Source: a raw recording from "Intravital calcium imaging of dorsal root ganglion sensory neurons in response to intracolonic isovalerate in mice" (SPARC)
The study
The authors expose the L6 dorsal root ganglion of isoflurane-anaesthetised NaV1.8-GCaMP6s mice by laminectomy, stabilise the spine and image the ganglion by confocal microscopy. They test whether isovalerate (200 µM), given into the colon through a rectal catheter, alters sensory neuron activity, and whether serotonin signalling is involved; a separate group gets the 5-HT3 receptor antagonist alosetron 10 minutes beforehand. Males and females were used.

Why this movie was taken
It is one of many raw recordings, made at baseline and after the enema; this mouse is in the isovalerate group, without alosetron. Another file from this mouse, Image3, is also in the set. Which protocol step this file covers, and when or whether the enema falls within it, is not recorded. Grey is GCaMP6s in NaV1.8 neurons, brighter when calcium rises. Single panel, 370 frames from 0 to about 375 s (about 1 frame per second), 1.66 µm per pixel, no printed clock or scale bar. Frames are lightly smoothed, gamma 0.7, with one contrast for the whole movie, so brightness cannot be compared between movies. Movement is not corrected. The recording was not chosen for its content and may be uneventful.

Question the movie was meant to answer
Which neurons in the ganglion, if any, change their calcium signal during the recording, when, and in what pattern?

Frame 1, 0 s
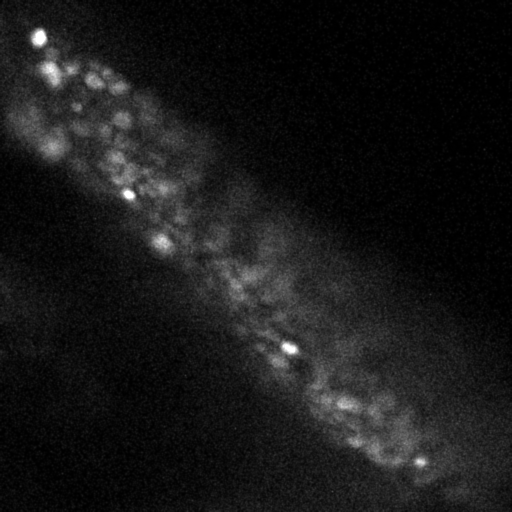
The L6 ganglion holds the cell bodies of sensory neurons whose axons run to the skin, muscle and pelvic organs on one side and into the spinal cord on the other. NaV1.8 marks mostly nociceptors and other small to medium neurons, and only a minority of these supply the colon. When such a neuron fires, spikes reaching its soma open voltage-gated calcium channels, and GCaMP6s brightens within a second or so, then fades over seconds. Isovalerate, a bacterial fermentation product, is known from other work to activate enterochromaffin cells, which release serotonin onto 5-HT3 receptors on nearby afferent endings. The experiment asks whether that relay reaches these somata; whether this file includes the enema is unknown.

At the start, most labelled neurons appear to be near resting calcium: rounded somata, clustered mainly toward the two ends of the ganglion, are dim but distinguishable, with hazier signal from cells probably out of focus. A few isolated somata are far brighter, including one at the upper tip, two along the lower-left margin and its continuation, and a weaker one at the lower tip. They may be firing, or may have persistently high calcium through injury or high reporter expression. A single frame cannot separate these; a change over time would.

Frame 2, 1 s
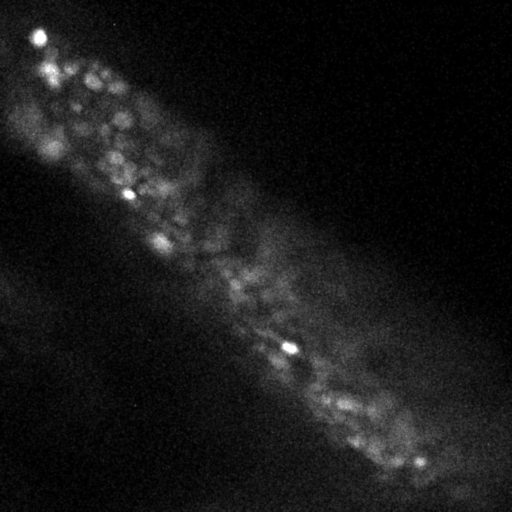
The bright soma in the lower half may still be gaining calcium: its saturated core widens slightly over this second while the cell stays in place. It is too bright for the display to show how much it rises, but a neuron filling with calcium during a burst would look like this. The other isolated bright somata, at the upper tip and along the margin, keep their level, and the dim clusters stay near their starting signal. One second is too short to separate sustained firing from persistently high calcium, because GCaMP6s takes seconds to fade after a burst.

A patch beside the lower-tip neuron becomes slightly more distinct. This could be a small calcium rise, or breathing or pulse moving the tissue slightly through focus. The faint strand running up the ganglion from the bright soma does not brighten with it, so if it is that neuron's axon it shows no calcium signal of its own; a row of neighbouring fibres is equally possible. The dark round gap beside the same soma could be a large neuron lacking NaV1.8, or a vessel.

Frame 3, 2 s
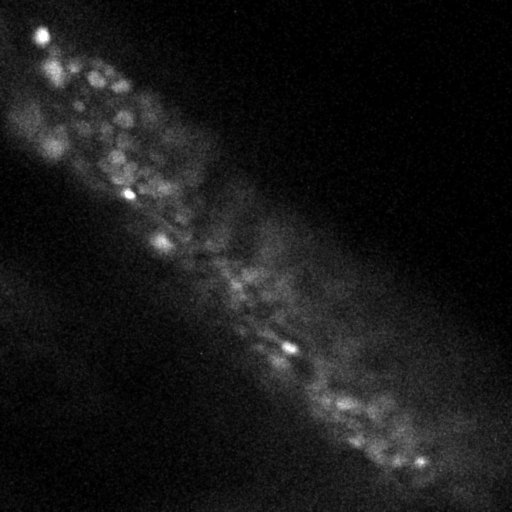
The lower-half neuron begins to lose calcium signal. Its saturated core shrinks to a fraction of its size at 1 s and its peak falls by about a tenth, while the soma and its neighbours stay in place. GCaMP6s would report the end of a burst this way, as calcium is pumped out faster than new spikes bring it in. The upper-tip and marginal somata keep their level, and most dim neurons stay near rest.

The upper end of the ganglion moves as tissue: the tip neuron and the somata just beneath it shift together by about 5 µm, while the lower half does not move. A breath is the likely cause. If the frame is scanned line by line from the top, a brief movement would displace only the part scanned at that moment.

The same movement probably explains the intensity changes there. The paired bright somata below the tip blur together and dim, and one at the end of the upper row looks crisper. Such mixed changes among cells moving together fit a focus shift better than firing.

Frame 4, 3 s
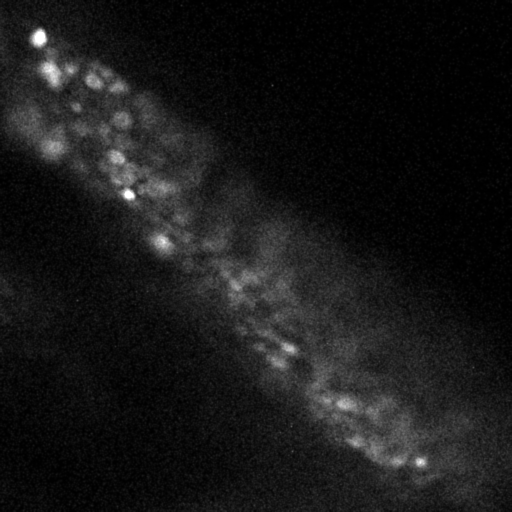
The lower-half neuron is clearing calcium. Its signal drops by about a third in this second, after starting to fall in the previous one, while the soma stays within about 1 µm of its place and the cell touching it keeps its level. A focus shift would have changed both. The drop is steep but continues an earlier decline, which fits GCaMP6s fading after a burst that was already under way when the recording opened.

Another soma may be starting to fire. In the cluster above the small bright marginal neuron, one rounded cell brightens by about a quarter, well beyond its usual fluctuation, though a small recoil of the tissue there means one frame is not decisive.

At the upper end, the tip neuron returns to its earlier position and the paired somata blurred at 2 s are distinct again, so the tissue is probably recoiling from the breath. The other bright somata hold their level.

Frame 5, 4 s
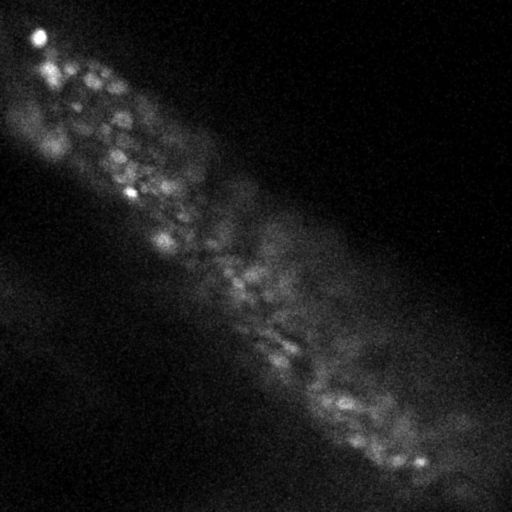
The lower-half neuron goes on clearing calcium: for a third second running its signal falls, now to under half of its peak, in ever smaller steps. This smooth, slowing decline fits GCaMP6s after a burst and does not follow the breathing, so the neuron was probably firing just before or as the recording began. The cell touching it still holds its level.

The middle of the ganglion moves as tissue. The larger marginal soma and the mid-ganglion cluster shift together by about 4 µm, and the small marginal neuron less, while the neurons at both tips stay in place. The displaced zone was the upper end at 2 s, which supports the idea that a brief breathing movement falls on a different part of each line-by-line scan. The larger marginal soma softens and dims within this zone, a focus effect.

The soma in the cluster above the small marginal neuron, which brightened at 3 s, remains above its starting level despite the shift, so a small calcium rise there is plausible.

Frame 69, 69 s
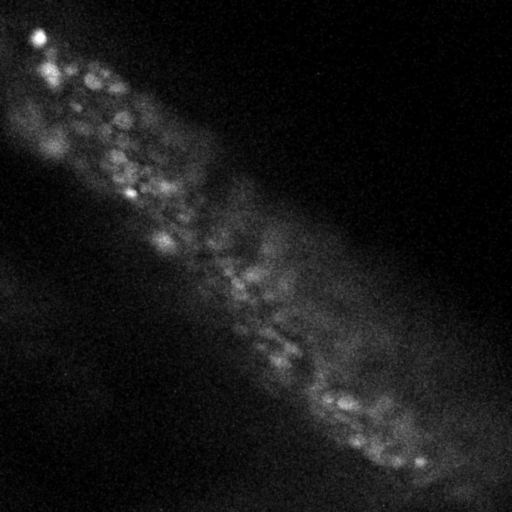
Several neurons fire brief, separate calcium transients during this minute and are mostly back near rest by 69 s. The lower-half neuron finishes clearing its first burst by about 7 s, then fires again near 16 and 26 s, with a weak event near 62 s. Each rises within about a second and fades over a few, in a cell that stays in place. A small soma just above it also fires near 16 s, as do two or three others in the lower half between 14 and 18 s, which may be chance or a brief shared input. The soma in the cluster above the small marginal neuron peaks at about 5 s and fades.

A large, hazy neuron in the middle of the ganglion, probably just out of focus, brightens near 12, 40 and 66 s. Regular spacing suggests either a rhythmic input or a firing rhythm of its own.

The upper-tip, paired upper and marginal somata remain bright, outlasting any single burst. The small marginal neuron has lost more of its signal than its neighbours, and the lower-tip neuron has weakened unevenly, so general bleaching does not fully explain them. Several upper somata show darker centres, consistent with reporter excluded from the nucleus.

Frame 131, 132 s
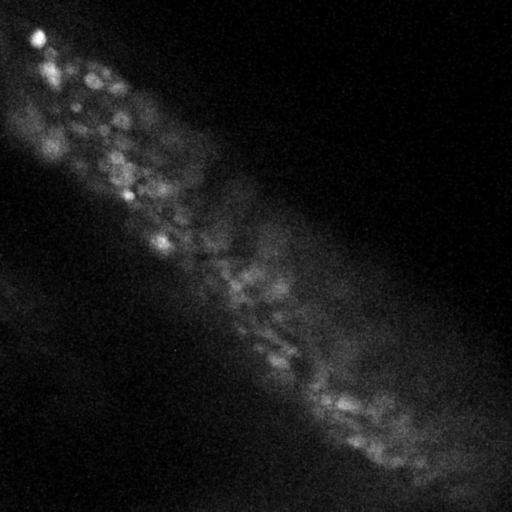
The lower-tip neuron loses most of its calcium signal, between about 85 and 95 s. It stays in place and simply fades, while a bright soma farther up the same end keeps its level, so the end of a long spell of firing followed by calcium clearance is likelier than a change of depth.

Other neurons keep firing brief, mostly unsynchronised transients. The lower-half neuron fires near 79 and 90 s. The small soma just above it fires near 73, 102 and 109 s, more than doubling its signal in the first. The hazy mid-ganglion neuron repeats near 91 and 120 s, keeping its interval of 24 to 28 s, and a smaller soma farther up the ganglion brightens repeatedly from about 83 s onward.

In the cluster above the small marginal neuron, a broad, grainy soma brightens by about half at 128 s, falls within three seconds and is rising again by 132 s. Such repeated rises suggest calcium entry in that cell or in overlapping ones, not drift into focus. The upper-tip and larger marginal neurons remain bright. Rarely are more than two or three neurons active together.

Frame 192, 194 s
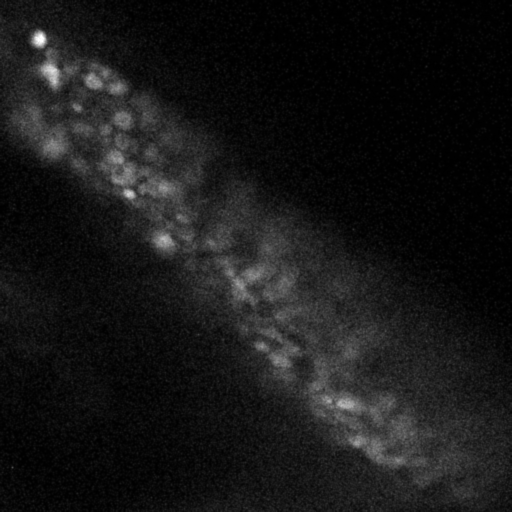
The ganglion produces its one large coordinated response in this minute: more than twenty neurons, scattered through the middle and lower half with a few in the upper, raise calcium in two waves and are mostly back near rest by about 175 s. The lower-half neuron leads, rising from about 133 s and staying high, with dips, until it fades between about 165 and 180 s. Others join from 135 s, and a first wave of about twenty active neurons peaks near 149 s. Most fall by 155 s, then a larger wave peaks at 162 to 164 s, when two deeper somata reach about four times their resting signal. The tissue hardly moves and no cells dim in exchange, so focus does not explain it.

Neurons this far apart probably share an input, such as a contracting or filling pelvic organ, rectal distension or a body movement. The movie does not show which.

One upper soma, previously dim, rises only at about 157 s, stays high for some 30 s and is still above rest at 194 s. The small soma above the lower-half neuron fires several times, including at 193 s, and the hazy neuron keeps its rhythm through both waves. The lower-tip neuron stays dim.

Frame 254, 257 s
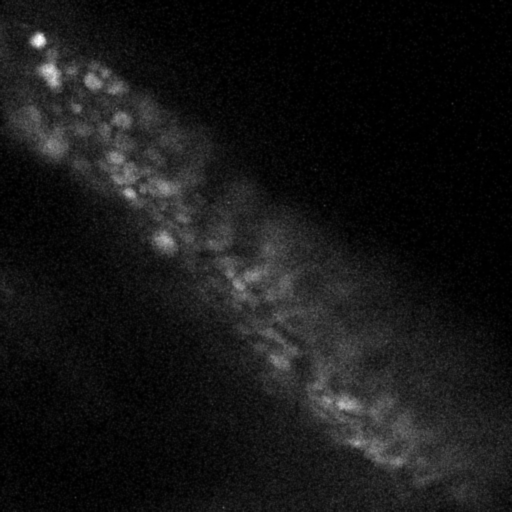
Activity falls back to scattered single neurons, and the coordinated response does not return. The lower-half neuron, which led it, stays at rest throughout, and at most two or three neurons are active together.

The small soma just above it fires near 209 and 245 s, rising within a second or two and fading over a few. It is faint at 257 s because it lies between events, as expected from GCaMP6s clearing, not because the tissue has settled. The hazy mid-ganglion neuron brightens near 217 and 241 s, still at 24 to 29 s intervals, so its rhythm survived the large response. A smaller soma near it is active from about 207 to 222 s and again near 241 s, and one soma in the upper half fires once near 231 s.

The lower-tip neuron partly recovers for a few seconds near 238 s and fades again. This shows it was still in view and able to raise calcium, which supports its earlier loss being a fall in calcium. The upper soma that rose late in the response returns to near rest. The upper-tip, paired upper and larger marginal neurons stay bright.

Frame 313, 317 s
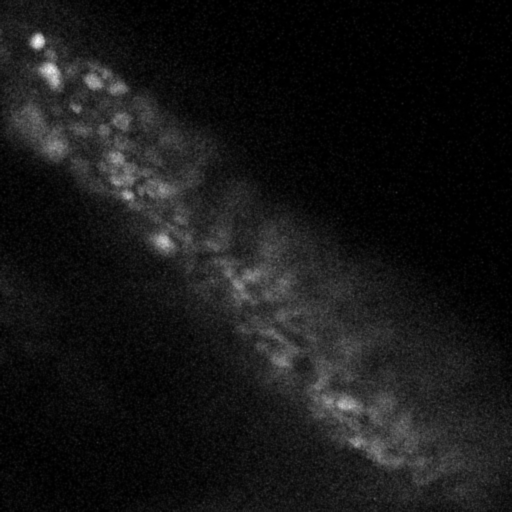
The ganglion is quiet except for a few neurons that fire on their own. The small soma just above the silent lower-half neuron fires near 271, 282 and 304 s, each time nearly doubling its signal and fading over several seconds, so it is a repeatedly active neuron. The hazy mid-ganglion neuron continues near 265 and 296 s, and another mid-ganglion soma fires near 308 s. No group brightens together.

The upper-tip, paired upper and larger marginal neurons stay bright beyond five minutes, although the upper-tip neuron is a little weaker. Persistently high calcium or strong reporter expression remains the simplest explanation; steady firing is not excluded.

The small marginal neuron has now lost about half of its starting signal in a smooth decline. The larger marginal neuron beside it has barely changed, so uniform bleaching cannot account for this. Slowly falling calcium or a small change of depth could.

In the middle of the ganglion, labelled profiles switch between beaded and linear within seconds as the tissue moves, so their shape partly reflects breathing.

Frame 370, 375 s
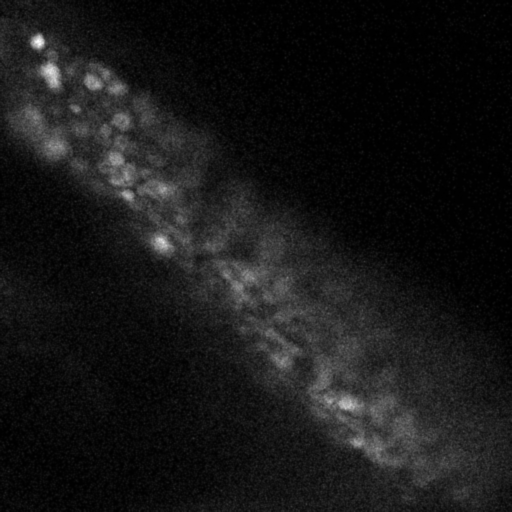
The recording ends with a few neurons still firing singly and one just beginning a transient. A mid-ganglion soma rises in the last two frames, to more than one and a half times its resting signal, and the hazy neuron beside it started another of its regular rises at about 372 s, after events near 326 and 350 s. A soma next to the dark gap in the lower half fires near 325 and 364 s, and the small soma above the silent lower-half neuron near 333 and 351 s. The coordinated response does not recur.

The upper-tip, paired upper and larger marginal neurons are still bright after more than six minutes, so persistently high calcium or strong reporter expression remains likelier than a burst. The small marginal neuron has not clearly dimmed further. Several upper somata show crisper rims around darker centres, probably nuclei that exclude the reporter; they sharpen without brightening, which suggests better focus.

Ongoing single-cell activity therefore forms a background against which any isovalerate response must be judged. Whether the enema falls within this file is unknown.

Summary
L6 sensory neurons carry signals from the body, including the colon, to the spinal cord. Spikes reaching the soma admit calcium, which GCaMP6s reports as a rise within about a second and a fall over seconds. For the first two minutes a few NaV1.8 neurons fired brief, mostly separate transients. From about 133 to 175 s, more than twenty raised calcium in two waves, peaking near 149 and 162–164 s. Afterwards only scattered single neurons fired.

The lower-half neuron opened the recording in a transient, fired again near 16, 26, 79 and 90 s (weakly near 62 s), led the large response from 133 s, faded between about 165 and 180 s, and then stayed silent. The upper-tip, paired upper and larger marginal neurons were bright throughout. Breathing shifted parts of the ganglion by up to about 5 µm for single frames.

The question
Answered for which neurons, when and in what pattern; not for the cause. Three patterns stand out: brief isolated transients; a coordinated two-wave response at 133–175 s, involving about twenty neurons at once in the first wave and slightly more in the second; and repeating events. A large, hazy mid-ganglion neuron brightened about every 26 s (range 21–30) from start to finish, and a small soma above the lower-half neuron fired about fifteen times. One upper soma rose at 157 s and took over 30 s to fall. The lower-tip neuron lost its signal at 85–95 s. Focus is unlikely to explain the response: most of the tissue moved less than 1 µm, the rises had transient shapes, and no cells dimmed in exchange. Dim or deep neurons may have been missed. With no enema time, none of this can be attributed to isovalerate. Smaller joint episodes also occur in this mouse's Image3 and in two recordings from alosetron-treated mice, so joint activity alone does not identify serotonin signalling.

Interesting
1. The coordinated response came in two waves about 14 s apart, in neurons spread over some 0.7 mm. A shared input is likelier than local coupling: a colon or bladder contraction, rectal distension by the enema, or body movement. Clustered firing of adjacent neurons driven by vessel movement is reported in injured ganglia (PMC12140901), but these neurons were widely scattered. I am confident of the pattern, not the cause. Record enema time and colonic and bladder pressure, compare vehicle and alosetron, and retrograde-label colon afferents, which are under a tenth of L6 neurons (PMC6513768).

2. The hazy neuron kept its rhythm of about 26 s through the large response, so the two probably have different sources. It could follow a slow visceral rhythm or fire on its own. My confidence in the rhythm is high, in its origin low. Pressure recording, or local anaesthetic on the peripheral nerve, would separate these.

3. The lower-tip neuron faded in place and briefly recovered near 238 s, which fits falling calcium. The small marginal neuron lost half its signal smoothly while the larger one beside it barely changed, which rules out uniform bleaching but not slow focal drift. A depth stack and a calcium-independent red marker would settle this.

